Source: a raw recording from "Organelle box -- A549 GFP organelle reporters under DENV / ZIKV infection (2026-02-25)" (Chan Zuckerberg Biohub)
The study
Live A549 human lung adenocarcinoma cells, each well carrying one GFP-tagged organelle marker, were imaged in 3D every 6 h on a spinning-disk confocal in two uninfected wells, one Dengue-infected well and one Zika-infected well.

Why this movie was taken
It is one of 18 uninfected control fields (wells A2 and B2) for the MAP1LC3B marker, for comparison with 9 Dengue and 9 Zika fields; it was not chosen for what it shows and may be uneventful. This field is from well A2; no virus was added. Left: GFP-tagged MAP1LC3B, a marker for autophagosomes, as the archive's maximum projection, which may not span the whole cell depth; gamma 0.7, fixed contrast, brightest parts can saturate. Right: label-free phase reconstructed from brightfield, one plane of the same field. There is no nuclear, membrane or infection channel. Only 4 frames, at 0, 6, 12 and 18 h after the first frame; cells can move, divide or detach unseen between them. 0.352 µm per pixel; fluorescence is reduced in size. No correction for bleaching, drift or focus was added. Fields of one well may overlap and are not independent replicates.

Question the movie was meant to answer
How do the distribution and brightness of GFP-MAP1LC3B, and the cells' shape and number, compare across 18 h without virus?

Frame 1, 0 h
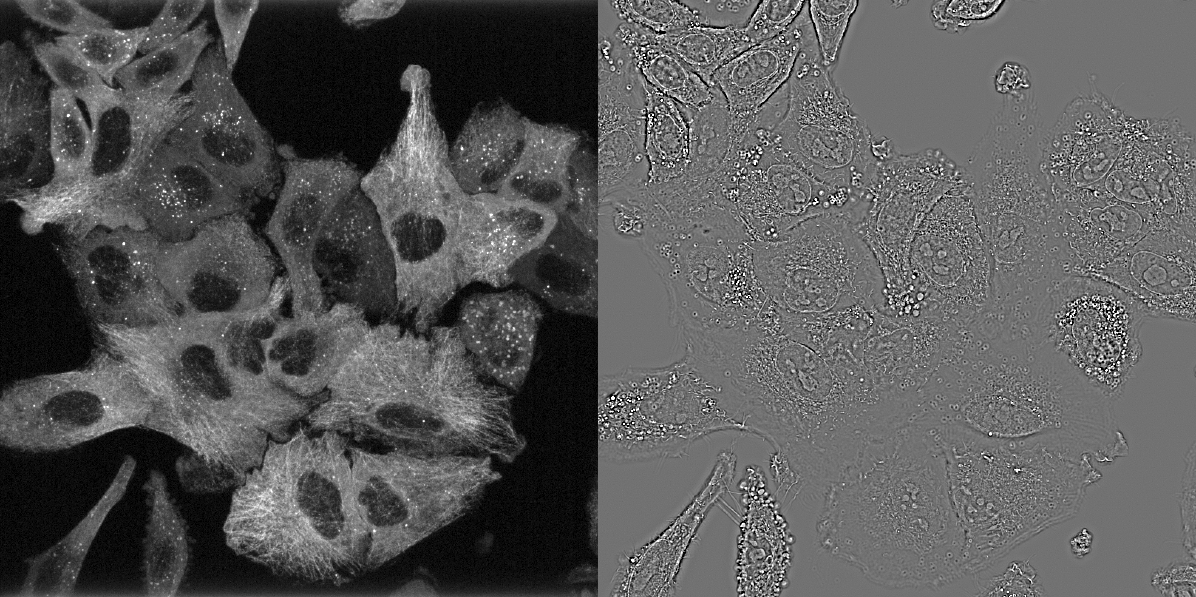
These A549 lung carcinoma cells carry GFP-tagged LC3B, a small protein held in a cytoplasmic pool until autophagy couples it to lipid on growing autophagosome membranes. From other work, autophagosomes then fuse with lysosomes, where LC3B inside is degraded and GFP fades in the acid, so puncta number reflects the balance of formation and clearance, not flux. The experiment asks how that balance, and the cells themselves, drift over 18 h without virus, as a baseline for Dengue and Zika.

At the start the cells are mostly spread, adherent and in patches covering about two thirds of the substrate. Much of the LC3B is not in puncta: it fills the cytoplasm and, in the brightest, flattest cells, lines fine filaments running toward the edges and into one tapering protrusion. These are probably microtubules, which LC3 can bind. Nuclei hold only about a quarter of the cytoplasmic signal, although soluble EGFP-LC3 was nuclear-enriched in transfected COS-7 cells (PMC2843706), so much of this pool may be tethered in the cytoplasm. Most other cells hold a modest number of puncta, often near the nucleus, consistent with basal autophagy. One compact cell differs, with many large puncta; it may be stressed or clearing autophagosomes slowly. Its coarse granules in phase do not coincide with the puncta, and several equally granular cells have few puncta, so the granules are probably another organelle. Several cells have lobed nuclei. LC3B level clearly differs between cells, so brightness alone cannot rank their autophagy.

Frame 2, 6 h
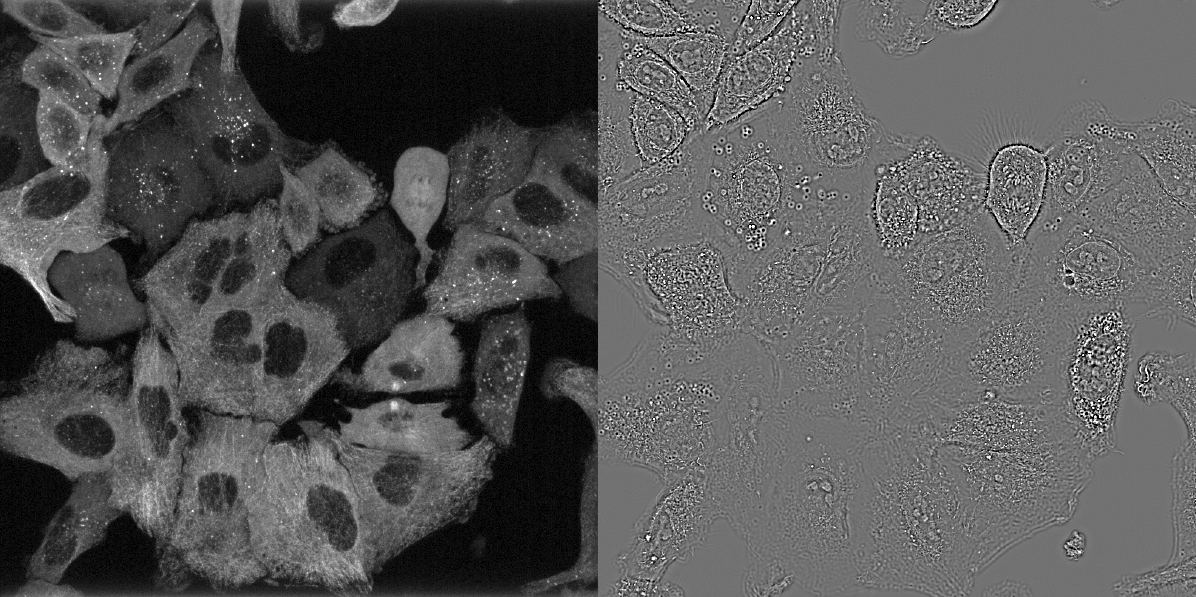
The cells are still cycling and spreading. One cell has rounded up, keeping retraction fibres on the substrate and a thin tail. Its LC3B shows neither interphase filaments nor a nuclear void; instead two dark bands, probably the separating chromosomes, lie about 9 µm apart with brighter LC3B between them, as expected on the spindle midzone in anaphase. It may be the cell that had the tapering protrusion. Nearby, where one broad filament-lined cell lay, two smaller cells with small nuclei face each other across a narrow cleft with one bright LC3B spot on either side. They are probably daughters finishing cytokinesis, the spots marking LC3B on the dense microtubules beside the midbody; an aggregate is possible. The anaphase cell and this pair have almost no puncta, fitting the known repression of autophagosome synthesis in mitosis and its return after division (PMC7138195). Another compact adjoining pair, with faint nuclei and few puncta, may also be recent daughters.

Cells now cover about 70% of the formerly open lower-left area. Filaments persist but look weaker in several flat cells, which could reflect microtubule reorganisation, less LC3B or slightly softer focus. The puncta-rich cell has elongated and remains attached, with fewer puncta, so it was not simply dying. Lobed nuclei persist in a broad group of flat cells, but faint borders between some of them favour close neighbours over one multinucleate cell. Compact spots are fewer than at 0 h, partly from focus and weaker filaments, so nothing suggests induced autophagy.

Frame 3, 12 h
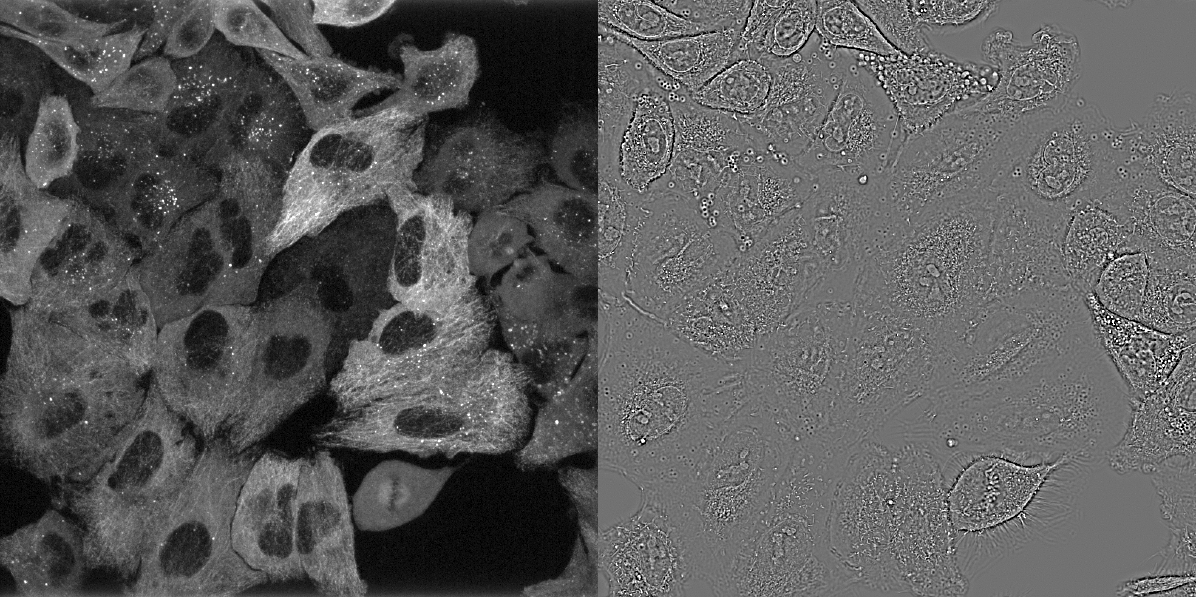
The culture keeps dividing and respreading, with LC3B tracking the microtubule cycle. The anaphase cell is gone; two bright, flat, filament-lined cells near its old site are probably its daughters, though neighbours could have moved in unseen. The two cells across the cleft seem to have spread, and their facing bright spots have gone, favouring a transient midbody over an aggregate. Puncta are present again in all these cells, as expected if autophagosome formation resumes after division.

Filaments are also prominent in them, fitting regrown interphase microtubules. At the lower edge another cell has rounded, with retraction fibres and a central dark chromosome plate flanked by LC3B on the two half-spindles, probably metaphase; it has no distinct puncta. Beside it, where one broad cell with a single large nucleus lay at 6 h, two filament-bearing cells with lobed nuclei now meet along a straight border, probably daughters of another division in this interval. On the right, two compact cells with small, irregular nuclei and bright spots near their junction look like new daughters too, and are nearly free of puncta.

Cells now cover about 80% of the field. The broad group with lobed nuclei is resolving into separate cells, which weakens the case for multinucleation. Puncta stay concentrated near nuclei in some dim cells. Compact spots recover part of their 6 h fall but do not exceed the 0 h density, consistent with basal autophagy.

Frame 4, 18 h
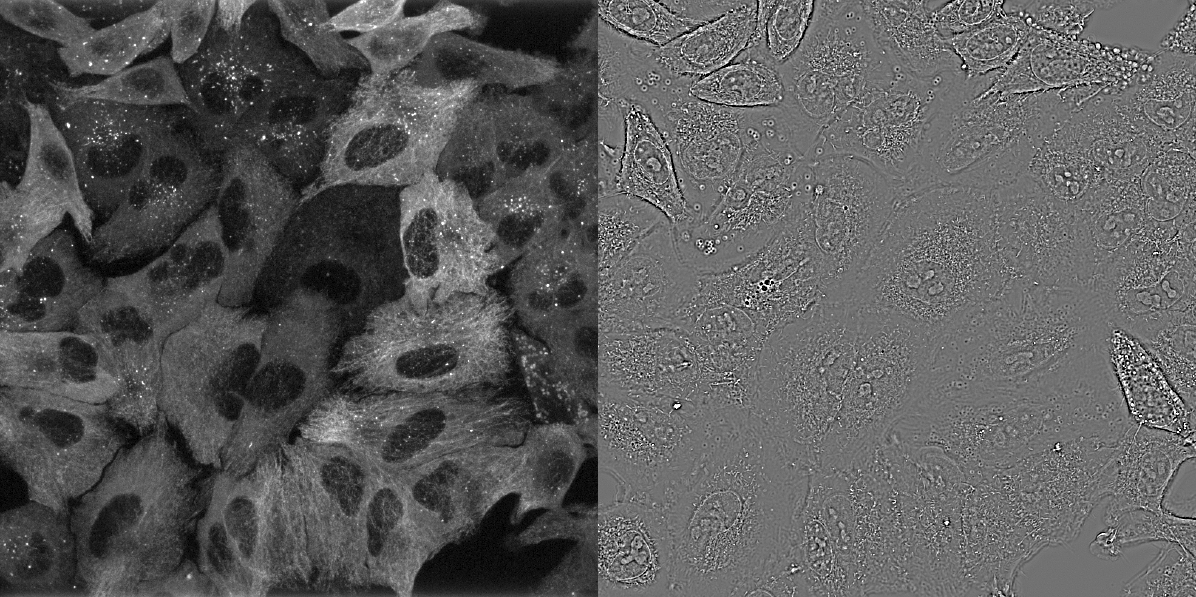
The cells are completing their divisions and packing toward confluence, with LC3B returning to its interphase pattern. The rounded metaphase cell at the lower edge is gone. Flat, filament-bearing cells fill most of the gap around it, probably including its daughters, though migrating neighbours cannot be excluded. On the right, flat cells with LC3B-dark nuclei occupy the site of the compact pair and now carry clusters of perinuclear puncta, fitting daughters that have respread and resumed autophagosome formation. No clearly mitotic cell remains, which is too small a sample to show slowed cycling. Cells now cover 85 to 90% of the field.

Near the centre, two neighbouring cells have brought their nuclei almost together, but a visible boundary suggests crowding or overlap rather than fusion. Several bright cells look about 10% dimmer without having clearly spread, so lower LC3B, bleaching or focus is likelier than thinning; the weak expressor beside them, which has spread widely, may be diluted by thinning. That weak expressor stays nearly puncta-free, whereas its bright neighbours keep puncta at about the same density. A narrow, granular, dim cell on the right is crowded with large puncta and may be the puncta-rich cell seen earlier. With compact spots no denser field-wide than at 12 h, autophagosome abundance looks broadly steady, although flux remains unknown.

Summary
These A549 cells keep LC3B in a cytoplasmic and filament-associated pool, and basal autophagy draws on it to form autophagosomes. At 0 h, spread cells in patches with open substrate between them show cytoplasmic LC3B, dark nuclei, probable microtubule decoration in the brightest cells, and modest, often perinuclear puncta. At 6 h one rounded cell is probably in anaphase, with LC3B brighter between two chromosome bands, while a neighbouring pair faces each other across a cleft with bright spots, probably late cytokinesis. By 12 h flat, filament-bearing cells occupy both sites, another cell is probably in metaphase, a broad cell at the lower edge has probably divided, and a compact pair has appeared on the right. By 18 h flat cells with interphase-like LC3B fill these sites and most gaps. Loss and return of filaments around division fits microtubule rebuilding, although parentage across 6 h gaps is inferred. Puncta are nearly absent from dividing cells and present again in their probable daughters, but persist elsewhere without a field-wide rise, consistent with formation and clearance staying roughly balanced.

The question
Partly answered. All four frames show LC3B in cytoplasm, filaments and scattered puncta, with nuclei dark in interphase cells. Cell cover rises from about two thirds of the field to 85 to 90%, and nuclei counted by eye from about 31 to about 44; divisions are visible, but migration contributes. Mean GFP over cell area falls about 18% in 18 h, and by 6 to 17% in two fields of the other uninfected well, through lower LC3B, bleaching, spreading or focus; differences between cells are larger. Compact spots per cell area dip by about 40% at 6 h and partly recover. Slightly softer focus and weaker filaments explain part of this, and in the crowded upper-left group, where filaments are fewer, spot number stays nearly constant. The small sample cannot show any virus effect, and puncta abundance does not measure flux.

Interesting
1. Bright, flat cells carry LC3B on filaments at every time point, and nuclei hold only about a quarter of the cytoplasmic signal, whereas EGFP-LC3 was nuclear-enriched in transfected COS-7 cells (PMC2843706). Microtubule binding may hold LC3B in the cytoplasm; fairly confident of filaments, less of the cause. Test with a tubulin label, nocodazole and a lipidation-deficient LC3B (G120A).

2. The probable anaphase and metaphase cells show no distinct puncta, and probable new daughters very few. This fits repression of autophagosome synthesis in mitosis (PMC7138195). Their brightness alone would not hide large puncta, but puncta outside the projected depth could be missed; moderate confidence from few cells. Test with frequent 3D imaging, a chromatin marker and an early marker such as WIPI2 or ATG13, because LC3 puncta can outlast their formation.

3. Several cells have lobed or apparently fragmented nuclei. A broad group that looked multinucleate at 6 h lies in separate cells by 18 h, so lobing is clear but multinucleation is not. Faulty chromosome segregation or nuclear deformation, common in cancer lines, could cause it. Test with nuclear and membrane labels and lineage tracking, and ask whether these cells differ in puncta.

